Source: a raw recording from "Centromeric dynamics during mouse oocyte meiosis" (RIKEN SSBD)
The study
A collection of confocal time-lapses of mouse oocytes in meiosis, concerned with SUMO, PIAS ligases, Sgo2 and PP2A at centromeres, and with centromeric cohesion.

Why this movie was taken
It is one of several recordings of single oocytes expressing mNeonGreen-CENP-C, a centromere protein fusion. Other files show mNeonGreen-PIAS1-CENP-C or a dominant-negative PIAS1; CENP-C alone is probably the comparison for the PIAS1-CENP-C fusion, but the record does not say so. Left panel: fluorescence, a maximum projection of 10 planes 2.7 µm apart; green is mNeonGreen-CENP-C, magenta is H2B-mCherry (chromosomes). Right panel: transmitted light, middle plane only. Field 30 µm, 0.068 µm per pixel. 59 frames about 15 min apart, 0 to 872.7 min; no drug or stimulus time is given, and the stage at the first frame is not recorded. Limits: depth is lost in the projection, contrast is fixed per channel for this movie alone, images are smoothed (gamma 0.8), and bleaching is uncorrected. Two frames are missing and black. Jumps of the whole field are probably re-centring by the microscope. The recording was not chosen for what it shows and may be uneventful.
Question the movie was meant to answer (inferred): in an oocyte expressing the CENP-C fusion without PIAS1, how do the CENP-C signal and the chromosomes behave over the recording?

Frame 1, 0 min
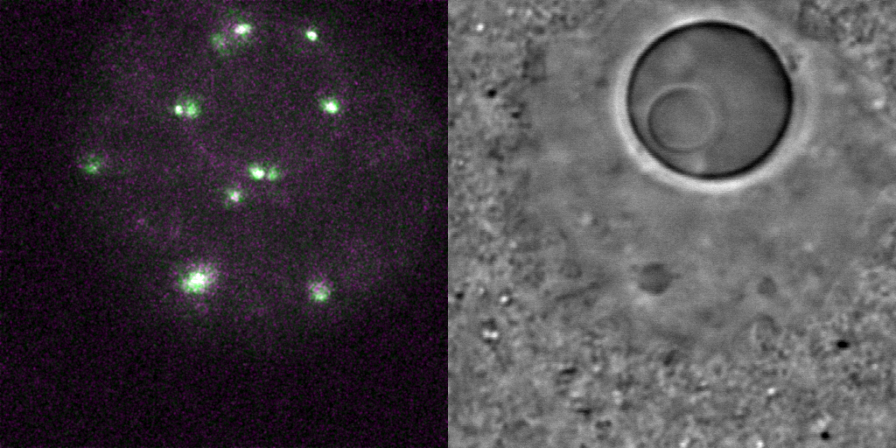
This mouse oocyte is still in prophase I arrest, with its nucleus, the germinal vesicle, intact: a smooth region about 25 µm across lies clear of the granular cytoplasm and holds a large nucleolus, roughly 11 µm wide with a vacuole inside, plus two small nucleolus-like bodies. Unbound CENP-C and H2B fusions fill this space as a haze that stops at its edge, so the envelope is still a barrier.

A mouse oocyte carries 20 bivalents, paired homologues held together by cohesin and crossovers, with each centromere near a chromosome end. CENP-C sits at the inner kinetochore and so marks the centromeres. When arrest lifts, CDK1 normally drives nuclear envelope breakdown, chromosome condensation and spindle assembly. Separase then cuts arm cohesin at anaphase I, while Sgo2–PP2A protects centromeric cohesin until meiosis II. This recording probably serves as the comparison for tethering the SUMO ligase PIAS1 to centromeres.

CENP-C now marks only about a dozen foci, too few for 40 homologues, so centromeres are probably clustered, although projection merges some. Most foci overlie the rim of the large nucleolus, and two coincide with the small bodies, which fits the known association of mouse pericentromeric heterochromatin with nucleoli. H2B is brightest at these foci and faint elsewhere, so the chromosome arms are still decondensed. A weak H2B shell also follows the nucleolar surface, barely above the haze, so the chromatin cannot be classed firmly as surrounding the nucleolus or not.

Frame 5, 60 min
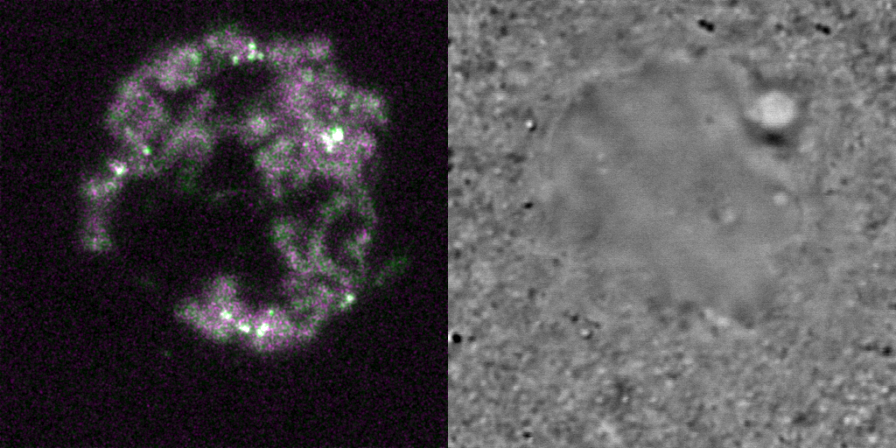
The oocyte has left prophase arrest and is undergoing germinal vesicle breakdown, within the last 15 minutes. Up to 45 min the nucleus kept its nucleolus, diffuse H2B and a handful of large CENP-C foci. By 60 min the nucleolus has disassembled, and the haze of unbound CENP-C and H2B fusion that filled the nucleus has fallen almost to the cytoplasmic level, so the envelope no longer holds soluble proteins in. Such speed fits a switch-like rise in CDK1 activity, which was not measured.

The chromosomes have condensed into thick, tangled H2B threads. They lie mostly in an open shell along the former nuclear periphery, still about 21 µm across, so the former nuclear space has not collapsed; the smaller clear area in transmitted light, about 17 µm with a ragged edge, is a single plane and may lie off the widest part. Several CENP-C clusters now resolve into smaller foci, consistent with centromeres separating as nucleolar and heterochromatin associations loosen. CENP-C-channel signal also follows the arms, probably excess fusion bound along chromatin. A refractile body at the nuclear edge could be a nucleolar remnant or an unrelated vesicle.

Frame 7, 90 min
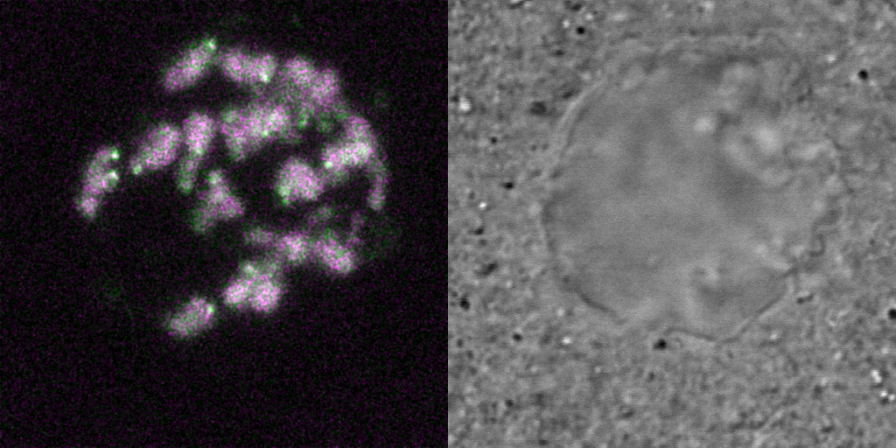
The oocyte is completing condensation and resolving its chromosomes into individual bivalents. At 75 min the H2B threads had thickened into cords that still touched; by 90 min most have become separate, stubby bodies about 3–5 µm long. I count roughly 15–18, short of 20 because some overlap in projection. In other systems condensins and topoisomerase II drive this shortening and untangling.

The large CENP-C clusters had already broken up by 75 min. Smaller foci now sit at the ends or edges of several bivalents, as expected for near-terminal mouse centromeres. Losing these bright clumps probably reflects dispersal rather than loss of CENP-C. The arms still carry strong CENP-C-channel signal, almost as bright as the H2B they overlie, so the foci stand out poorly.

The bivalents still spread over about 20 µm, so a forming spindle (unlabelled) has not yet gathered them. The clear area now has a sharp, wrinkled rim. Unbound fusion has not built up inside it again, so this rim is probably residual, leaky envelope or lamina. The refractile body has faded into a granular patch, compatible with a dissolving nucleolar remnant.

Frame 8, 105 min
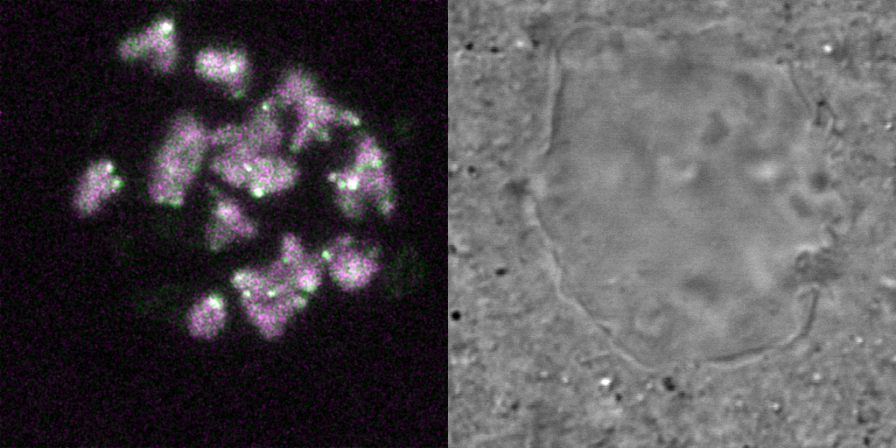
The oocyte is in early prometaphase I, with its bivalents condensed but not yet drawn together. They still span about 21 µm and have shifted into fewer, partly overlapping H2B groups, which projection could exaggerate, so this is not clear evidence of spindle capture. One bivalent has a cross shape with a CENP-C focus at an arm tip, as expected for homologues joined at a chiasma with near-terminal centromeres.

CENP-C foci stand out more sharply, often at chromosome ends or edges, and the isolated bivalent at the periphery carries two side by side at one end. These could be the two homologues' centromeres or separated sister kinetochores. The sharpening may reflect compaction or added CENP-C, but focus also contributes.

The nuclear rim persists as folded stretches, with a poorly defined, granular side that suggests local envelope disassembly. The clear area now measures roughly 19 by 23 µm, close to the original nucleus, so granules still stay out of the former nuclear space.

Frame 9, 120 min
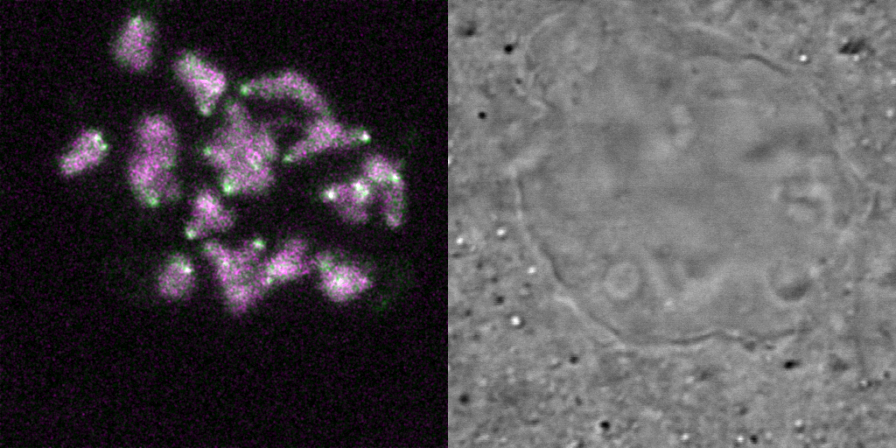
The oocyte is still in early prometaphase I, and its bivalents are resolving in place rather than being gathered. They now span about 23 µm, slightly more than before, and some groups that overlapped at 105 min have opened into separate bodies. That argues the earlier grouping was chance overlap or projection, not spindle capture, although microtubules are unlabelled.

Several bivalents show clearer arms. One elongated body, about 5 µm long, carries a CENP-C focus at each tip, as expected if the two homologous centromeres point apart while chiasmata hold the arms together; two overlapping chromosomes could look similar. Tension would be one cause, but condensation or rotation could also expose the ends. The isolated peripheral bivalent keeps its paired foci at one end, so that close spacing has lasted 15 minutes and this bivalent has not visibly stretched.

Rim fragments persist with gaps, and cytoplasmic granules remain largely excluded. Since unbound nuclear protein had already escaped by 60 min, the remaining barrier holds back only larger structures.

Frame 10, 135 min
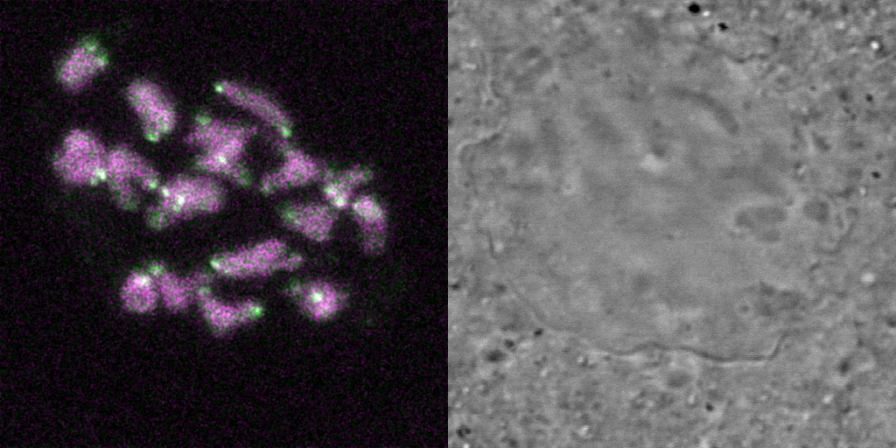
The oocyte remains in early prometaphase I: its bivalents are still turning and shifting within the former nuclear space, without gathering. They span about 22 µm, essentially as before, so any spindle forces (microtubules are unlabelled) have not yet compacted them.

One slender, curved bivalent, whose far end was merged with a neighbour at 120 min, now lies free. It is nearly 6 µm long with a CENP-C focus at each tip, as expected if chiasmata hold the homologues while their centromeres point apart. A second elongated body has a bright focus at one end and a fainter one at the other. The two do not share an axis, so this looks like bivalent shape or local pulling rather than organised bipolar stretching. The body that showed opposed foci at 120 min is now stubbier with weaker tips, if I follow it correctly, which favours rotation over lasting tension.

The rim survives mainly along one side and is indistinct elsewhere. Continued envelope disassembly is likely, though a changed focal plane could contribute. Granules still largely stay out.

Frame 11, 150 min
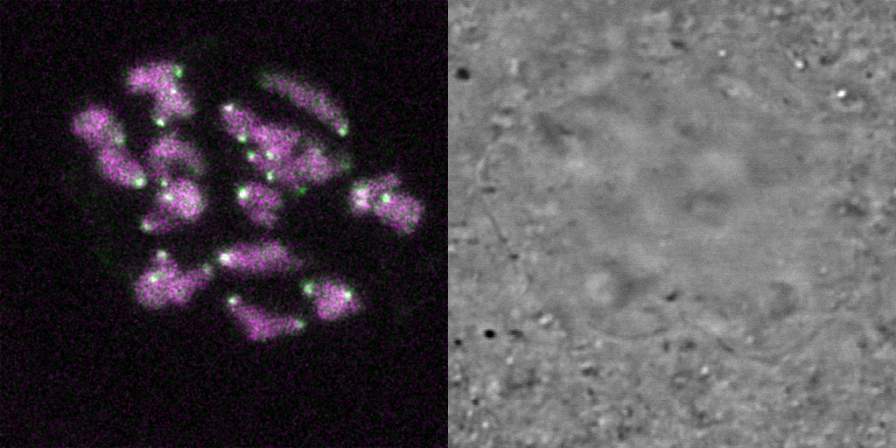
The oocyte is still in early prometaphase I: its bivalents have rearranged but not congressed. They span about 23 µm, so there is still no net gathering, and their long axes point in different directions. Spindle microtubules, which are unlabelled, may be pushing individual bivalents, but nothing here shows organised biorientation.

CENP-C foci now stand out better, largely because the arms are losing CENP-C: relative to H2B, the arm signal has fallen by nearly a third since 105 min, while the foci are at least as bright. Bleaching should dim both, so fusion bound loosely along chromatin is probably coming off while the centromeric pool stays. A V-shaped bivalent shows a focus at each tip, while its neighbour shows two about 2.7 µm apart, where one bright focus dominated before; rotation could explain that. The slender bivalent stays extended at about 6 µm, but one tip focus has faded, so lasting tension remains unproven.

The formerly isolated peripheral bivalent can no longer be identified confidently. The nuclear rim is fainter and thinner, consistent with further envelope disassembly or a different focal plane, yet granules remain largely excluded.

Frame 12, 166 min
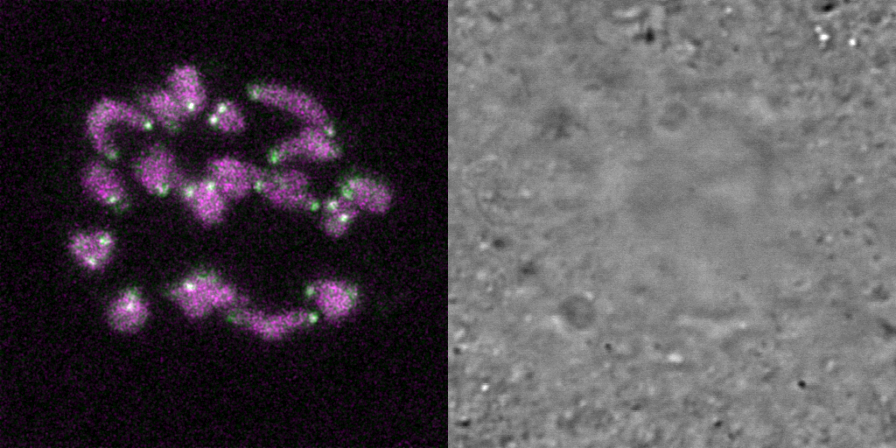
The oocyte is still in early prometaphase I, but its bivalents have moved apart from one another and now outline a central gap. At 150 min several overlapped near the middle. I now count about 18 H2B bodies, within a span of roughly 21 µm that is only slightly smaller. In other mouse oocytes, chromosomes lie around an early microtubule ball before congressing. That could explain the gap, but microtubules are unlabelled and projection hides depth.

A C-shaped bivalent carries CENP-C at both tips, only about 3 µm apart and facing inward, which argues against bipolar stretching. The slender bivalent again shows a focus at each tip, so its earlier fading was probably rotation or focus. The V-shaped one has opened from about 4.5 to 5.5 µm between foci, through pulling or reorientation.

The nuclear rim is now barely traceable and granules lie closer to the peripheral bivalents, consistent with cytoplasm mixing into the former nuclear space, although a focal shift could contribute.

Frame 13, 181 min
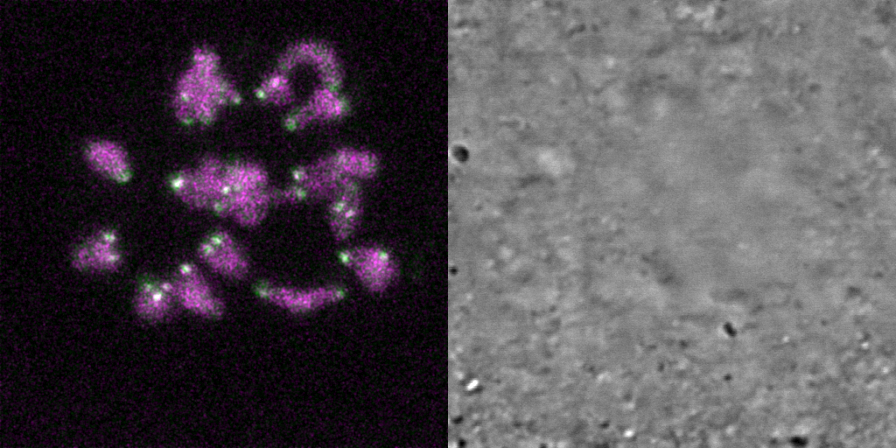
The oocyte is still in early prometaphase I: its bivalents keep reorienting without congressing. They still span about 22 µm, and a common shift of roughly 2 µm in many of them is more likely drift or re-centring than chromosome movement.

The central gap noted at 166 min has not lasted as one space, because overlapping bivalents now occupy the middle. That weakens it as evidence for a microtubule ball, although projection could place bivalents over one. More suggestive is the direction of the centromeres: several peripheral bivalents carry CENP-C at their inner ends with arms outward. Elsewhere, mouse oocyte kinetochores face the early spindle this way, but microtubules are unlabelled and some bivalents do not fit.

The V-shaped bivalent is now a shallow bow, its end foci still about 5.3 µm apart. Its extension has therefore lasted, compatible with sustained pulling but not proving it. A nearby slender body now arches sharply, unlike a bivalent stretched straight. The nuclear rim is no longer traceable, consistent with further envelope loss or a focal change.

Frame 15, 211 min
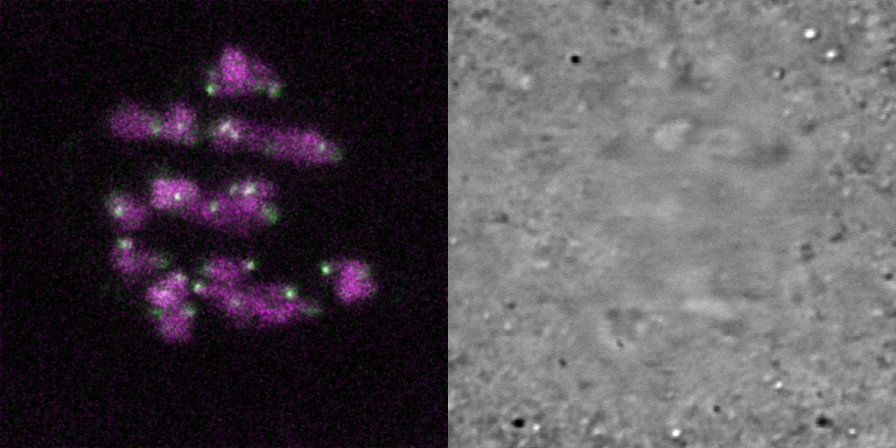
The bivalents are beginning to line up along a common axis, the first sign in this oocyte that a spindle is taking on direction. At 181 min their long axes pointed in many directions. By 196 min one central row was more evident, and now several elongated bodies lie roughly parallel in stacked rows. Their span along that axis has fallen from about 22 to 18 µm, mostly in the last 15 minutes, while across it they remain about 19–20 µm. Streaks in transmitted light run the same way, but the strongest mostly overlie H2B, so they are probably the bivalents themselves and say nothing about microtubules.

A bivalent at the edge of the group carries two CENP-C foci about 4 µm apart along the axis with its chromatin bulging outward, probably because its kinetochores are drawn toward the spindle. Another still lags apart, a CENP-C focus protruding inward. The arms have now lost more than half of the CENP-C signal, relative to H2B, that they carried at 105 min. This looks like early congression, but some long bodies may be neighbouring bivalents overlapping, and softer focus limits tracking.

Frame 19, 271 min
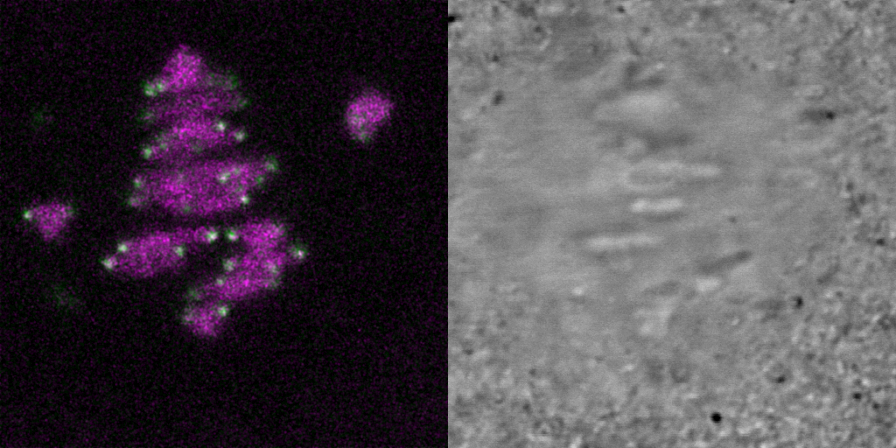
The oocyte has reached late prometaphase I: most bivalents have bioriented and been gathered toward a metaphase plate seen edge-on. CENP-C foci now lie mainly on the two sides of the H2B stack with arms between them, as expected when each homologue's kinetochore is pulled toward the opposite pole. Gathering was not steady. At 226–241 min the set spread again, to about 23 µm along the axis, as several bivalents lay to either side, while opposed foci 4–6 µm apart appeared in more of them. By 271 min the main group has narrowed to 13–14 µm, though it stays about 20 µm long across the axis, with an uneven lower part.

Two bivalents remain uncongressed, roughly 9–12 µm from the stack on opposite sides and probably near the poles. Faint CENP-C-channel patches, clearest from 241 min, lie off the two ends of the axis and not around the equator, so two poles are probably organising. In other mouse oocytes, fragments of acentriolar microtubule-organising centres regroup into two poles (PMC4501430), but no pole marker was used here.

Relative to H2B, the arms now keep only about a quarter of the CENP-C signal they had at 105 min. Centromeric foci remain bright, so selective loss from the arms is more likely than bleaching.

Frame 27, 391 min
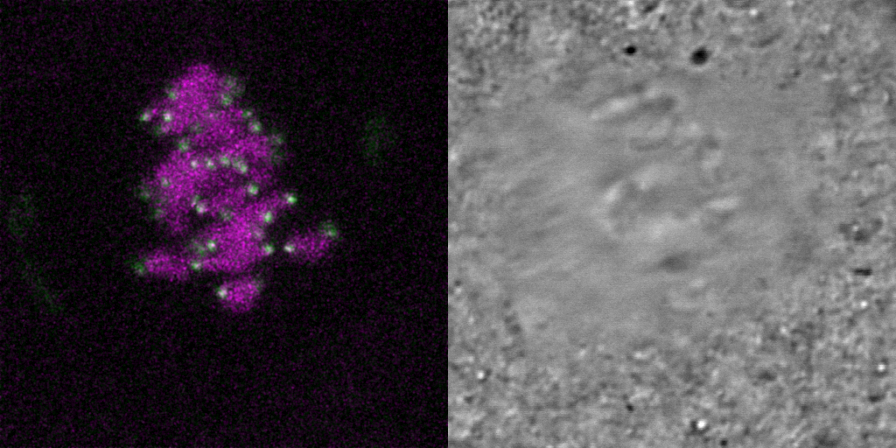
The oocyte now has a bipolar but still unsettled metaphase I-like arrangement, with no sign of anaphase: homologues have not separated into two sets. The two stragglers left the polar regions between 271 and 286 min, probably joining the plate over 10 µm or so, implying at least about 0.6 µm/min. Since then the plate has shortened from about 19 to 16 µm, but its breadth along the spindle axis, mostly 11–14 µm, has only fluctuated.

Individual bivalents still make excursions. One lay just off the plate at 316 min, and another sits beside it now with CENP-C foci at both ends, about 3–4 µm apart, as expected for a bioriented bivalent displaced toward one pole. Such imbalance probably reflects unequal or still-correcting kinetochore attachments. Foci crossing the middle of the plate may be offset or tilted bivalents overlapping in projection.

Compact CENP-C-channel clouds have flanked the plate since about 286 min, roughly 24–25 µm apart where poles would lie; they could be fusion at poles or autofluorescence. On one side they form two separate patches for much of this time, which would fit a broad pole not gathered to a point. The axis has tilted with the bivalents since about 346 min, suggesting modest spindle rotation.

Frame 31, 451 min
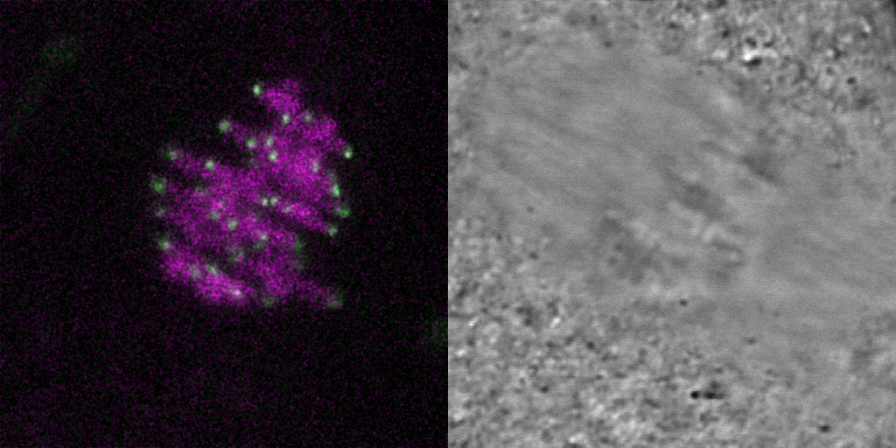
The oocyte is still in metaphase I, but its spindle is turning and probably lengthening around bivalents that have not separated. The axis of the bivalents and of the two faint clouds turns the same way throughout, by nearly 50° in an hour. The clouds move apart from about 25 µm at 391–406 min to 32 µm now. Their shared movement, with the chromosomes midway between them, makes them probably pole-associated rather than unrelated autofluorescence. A tilted spindle levelling into the imaging plane could also explain part of the lengthening.

Fine transmitted-light streaks now follow this axis well beyond the chromosomes, so these at least are probably spindle fibres. Elsewhere, actin and microtubule forces reposition mouse oocyte spindles before anaphase; re-centring prevents measuring migration here.

The bivalent displaced at 391 min had probably rejoined by 406 min, and others make smaller excursions. CENP-C foci at tapered bivalent tips suggest poleward tension resisted by chiasmata and arm cohesion. The plate remains about 14 by 15 µm, so longer poles have not brought tighter alignment.

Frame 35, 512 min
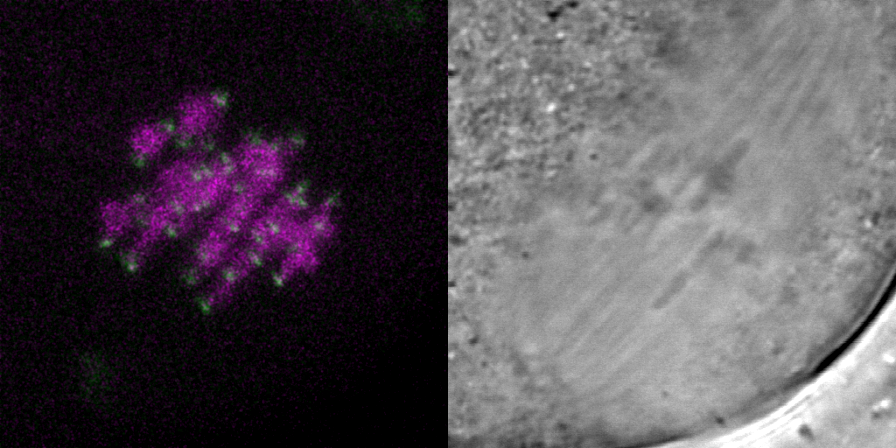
The oocyte is still in metaphase I, but its spindle has swung round and now lies near the cortex and roughly parallel to it. At 466 min the spindle pointed toward the nearest visible cortex, with the chromosomes about 21 µm from it. By 497 min it lay alongside, with the chromosomes about 13 µm away; they are now about 15 µm away. This fits the actin-dependent migration that makes mouse oocyte divisions asymmetric, although a changed focal plane could alter these distances. Over the last 15 minutes spindle and nearby cortex turned together by roughly 40°, so the whole oocyte may have rotated rather than the spindle alone.

The poles remain about 32 µm apart, so the earlier lengthening has stopped. Bivalents are sorted into clearer parallel rows, with CENP-C foci at many tips, yet the plate stays about 14 by 15 µm and homologues remain joined. About 7.5 h after breakdown, anaphase is not clearly overdue.

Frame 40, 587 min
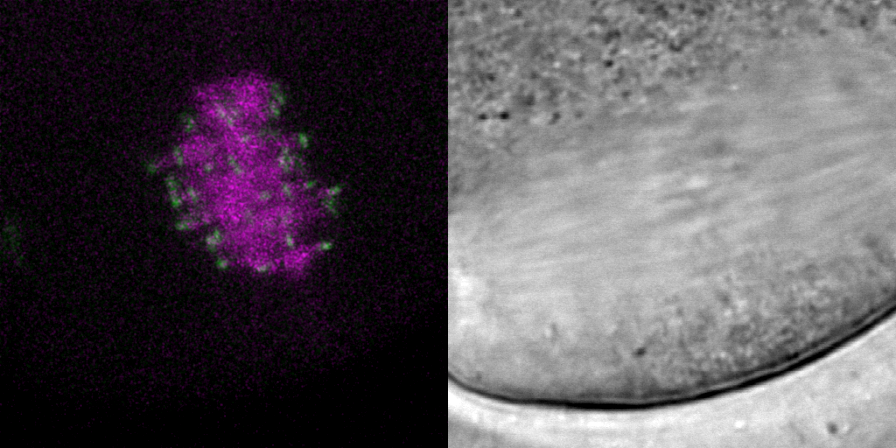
The oocyte is still in metaphase I, and its bivalents have tightened into a more convincing plate. Along the spindle axis, the main chromosome mass has narrowed from about 14 to 10–11 µm, mostly after 542 min. The separate rows have merged and the bivalents at its edges have drawn in, although a tilting plate could account for part of this. Many CENP-C foci now line the two poleward faces, as expected if bioriented homologues are under better balanced pull. Some foci still overlie the middle, and the homologues have not separated.

The spindle and nearby cortex have turned together by another 25–35°, favouring whole-oocyte rotation over independent spindle turning, as suspected at 512 min. The chromosomes are about 14 µm from the cortex, at most 1 µm closer than at 512 min, so there is no clear migration. One pole cloud has left the field, but the other stays about 16 µm from the plate centre, giving no sign of further spindle lengthening. At almost 9 h after breakdown, this alignment may precede anaphase, but APC/C activation cannot be read here.

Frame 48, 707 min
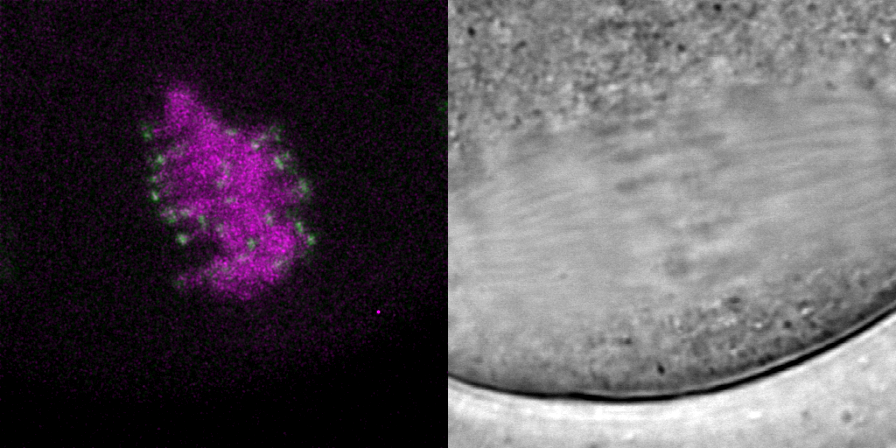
The oocyte is still holding metaphase I: its homologues remain joined, and the spindle is steady while individual bivalents move within the plate. CENP-C now forms two cleaner rows on the poleward faces, as expected for largely bioriented bivalents. The main H2B mass stays about 10 µm along the spindle axis, slightly narrower around 632–647 min and then back, so the tightening seen by 587 min has lasted without clear further progress.

Alignment is not static. One bivalent end reached roughly 3 µm beyond its row toward one pole at 647–662 min, and a fainter one projected the opposite way at 692 min; neither protrudes now. Such reversals probably reflect fluctuating kinetochore pulling or attachment correction.

The faint pole clouds, both at the field edges, are still at least about 32 µm apart. The whole-oocyte turning has stopped, and the plate is perhaps 1 µm nearer the cortex, too little to call migration.

Nearly 11 h after breakdown, anaphase is now late by many reports. Persistent checkpoint signalling, fusion expression or imaging stress could delay it; none is measured.

